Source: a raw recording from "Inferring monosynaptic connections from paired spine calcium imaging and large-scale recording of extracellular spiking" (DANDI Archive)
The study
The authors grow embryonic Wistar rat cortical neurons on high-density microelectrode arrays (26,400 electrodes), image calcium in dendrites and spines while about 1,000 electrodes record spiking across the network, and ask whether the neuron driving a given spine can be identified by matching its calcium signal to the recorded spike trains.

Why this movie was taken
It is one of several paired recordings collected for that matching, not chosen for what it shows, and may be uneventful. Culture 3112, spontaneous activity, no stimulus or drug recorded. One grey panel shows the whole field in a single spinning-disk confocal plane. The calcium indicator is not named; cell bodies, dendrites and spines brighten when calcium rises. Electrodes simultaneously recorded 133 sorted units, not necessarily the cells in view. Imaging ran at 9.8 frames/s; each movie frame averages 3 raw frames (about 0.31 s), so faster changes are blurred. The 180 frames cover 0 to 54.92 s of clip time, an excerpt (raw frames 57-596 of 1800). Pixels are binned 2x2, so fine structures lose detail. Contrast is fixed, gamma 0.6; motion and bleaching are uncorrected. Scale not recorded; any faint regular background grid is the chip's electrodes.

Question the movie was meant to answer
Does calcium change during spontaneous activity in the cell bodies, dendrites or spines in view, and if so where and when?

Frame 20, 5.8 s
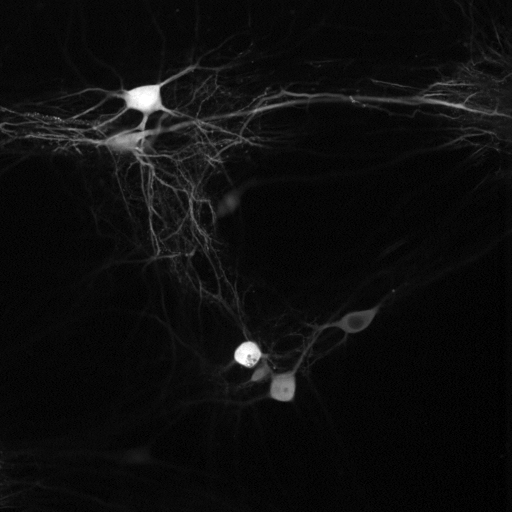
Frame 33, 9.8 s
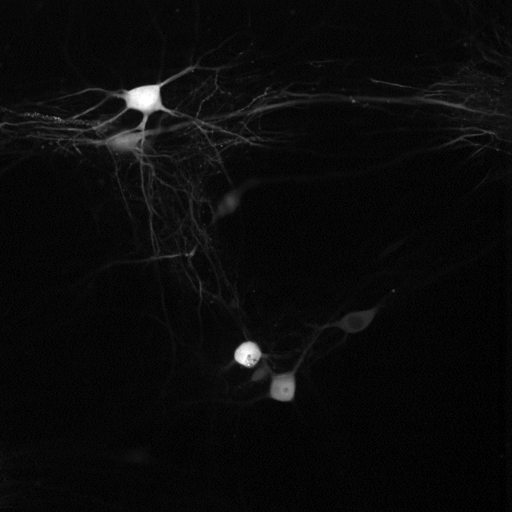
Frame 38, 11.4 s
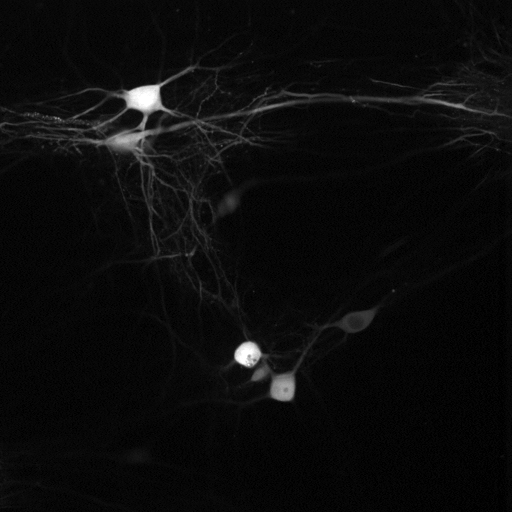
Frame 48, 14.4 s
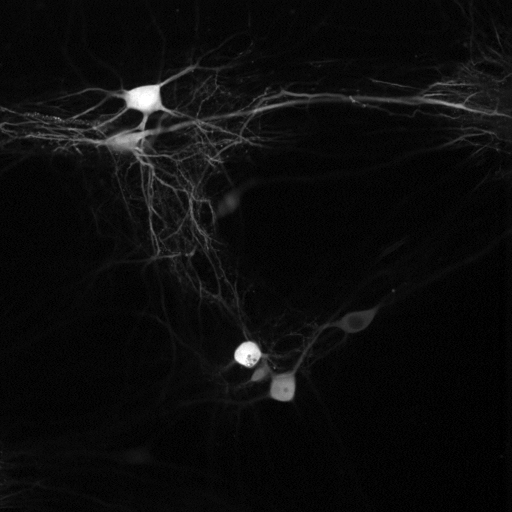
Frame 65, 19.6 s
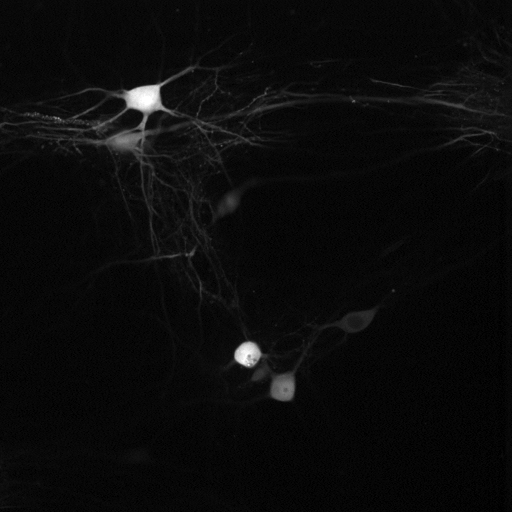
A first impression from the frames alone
A process and a soma lose calcium-indicator signal after each full burst and recover over seconds. Every sharply focused cell brightens in full bursts. This process instead dims by about a quarter to a third, is lowest one to two averaged frames after burst onset, and recovers over about three seconds; the blurred soma falls by about a tenth on the same course. The fall repeats with each full burst, is smaller after the 23.6 s burst and slight at 41.7 s, and is absent at 26.7 s. Its depth therefore follows how much of the population fires. Bleaching and steady focus drift would not reverse each time. Inference: a tonically active cell, possibly a neuron held quiet by burst-driven inhibition, pauses and loses its standing calcium. Alternatives are acidification dimming the indicator or a glial process. The background does not predict an inverse signal.

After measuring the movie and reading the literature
One cell dims whenever the network bursts
In one dish of rat cortical neurons, where the other cells measured light up with calcium during network bursts, one blurred cell and a nearby branched process that may belong to it instead lost signal in all nine large bursts, within about half a second, and recovered over a few seconds.

What causes the dimming is untested: no spike train, GABA block, cell stain, pH sensor or inert fluorophore is available. What is seen is as follows.

Network bursts brighten the culture every few seconds. In 9 of 9 full bursts, a blurred soma, a long process leaving it, and a branched horizontal process near its other pole dim instead. The five other somata measured all brighten. Two small bursts give no reliable dip, and the intermediate one a shallow dip. Dip size follows burst size, including among the nine larger bursts after allowing for preceding interval (soma partial r -0.85), though few events lie between small and full.

Without correction the processes lose 13-24% and the soma 5-10%. At the two cleanest stretches, correcting for light from both flanks gives 21-29%, so the first reader's quarter to a third is fair. The minimum comes at about 0.6 s. The horizontal process recovers with a time constant of 1-2 s, the soma 4.5 s.

Against the simplest reading, several regions show an onset rise. Two-sided profiles place most of it beside the ridge, but 6-11% remains at two crowded sites in 6 of 7 bursts. The soma core and isolated stretches show none. A brief discharge before a pause is therefore possible, and I raised its probability.

The main processing cannot readily create this. Averaging three raw frames blurs onset and could hide a short rise, but cannot make a repeated fall lasting seconds; 2x2 binning mixes neighbours, which here brighten and so hide the dip. Single-plane imaging leaves the soma blurred and the link between soma and horizontal process unproven. The excerpt gives twelve bursts and one such cell.

My best explanation (about 55%) is a neuron with raised calcium between bursts that is silenced or hyperpolarised during large ones. Tonic firing and inhibition are inferred. Acidification is less likely, since published recovery is near 11 s, though in fly terminals. A glial or unhealthy cell is not excluded.

No repeat was found: 0 of 4 movies where an injected dip was recovered in at least 10 of 12 trials. A fifth, 15975314, recovered 0 of 12 and is uninformative. None shows the same field.

The source paper could not be found or read; the dataset record does not mention it. The nearest opened paper infers pauses of tonic dopamine neurons from GCaMP. What remains new is a burst-locked, burst-graded inverse responder in cortical culture; ten searches are weak evidence that it is unreported. Searching the 133 sorted units for one that pauses at full bursts but not at 26.6 s is the next test, provided the cell was recorded.

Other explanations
1) Very brief participation in the burst then afterhyperpolarisation (about 20%, raised from 15% on re-check). For: residual onset rises of +6 and +11% at two sites, 6 of 7 bursts; adaptation models give post-burst recovery (PMC5808224). Against: no rise in the soma core or on the two cleanest stretches. Averaging three raw frames could hide a short rise.
2) Reduced calcium entry in a non-spiking cell: glial, injured, or extracellular calcium depletion (about 12%). Against: neuron-like shape; none of the 5 other somata measured dims. Not excluded, no staining.
3) Acidification dimming the indicator (about 10%). For: such indicators are pH-sensitive (established). Against: in fly terminals acidification tau 1.25 s, recovery 11 s (PMC4282566), against 0.6 s and 1-4.5 s here; a different preparation, so not decisive.
4) Optical or processing artefact (about 3%). Against: present before subtraction, anatomical, opposite sign on ridge and flank, absent in small bursts, registration within 0.25 px.

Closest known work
Nearest opened: PMC8177503, GCaMP in tonically firing dopamine neurons, from which pauses in firing are inferred. Same: calcium indicator used to detect a pause in a tonic cell. Differs: midbrain, in vivo, reward omission. Left as new: an inverse responder locked to, and graded with, network bursts in a cortical culture.
PMC3769619 (opened): phasic inhibition restricted to network bursts in neocortical slice cultures. Same: possible drive. Differs: no burst-suppressed cell in passages read.
PMC5808224 (opened): model of intrinsically tonic neurons with post-burst recovery. Differs: its neurons fire in the burst.
PMC4282566 (opened): activity-driven acidification; used to test the pH rival.
PMC8763242, PMC8326976, PMC10060165, PMC11081509 (opened): no inverse responder in the passages read.
PMC12295800 (abstract only): interneuron depolarisation block with pyramidal cells largely silent, seizure model.

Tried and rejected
Motion, saturation, bleaching and background subtraction as causes: rejected. Onset rise as real firing: mostly spill-over by two-sided profiles, but not fully rejected at two sites. Preceding interval as sole cause of dip size: rejected, n=9. Quiet-period correlation as proof of one cell: discarded. Second case in 15975315: not significant (minimum Z -2.8). Random-time null: total negative area reached 2363 px against 1266 real, because ordinary decays look negative at random times; largest component (107 against 501 px) does discriminate. The negative from 15975314: discarded after the injection control failed.

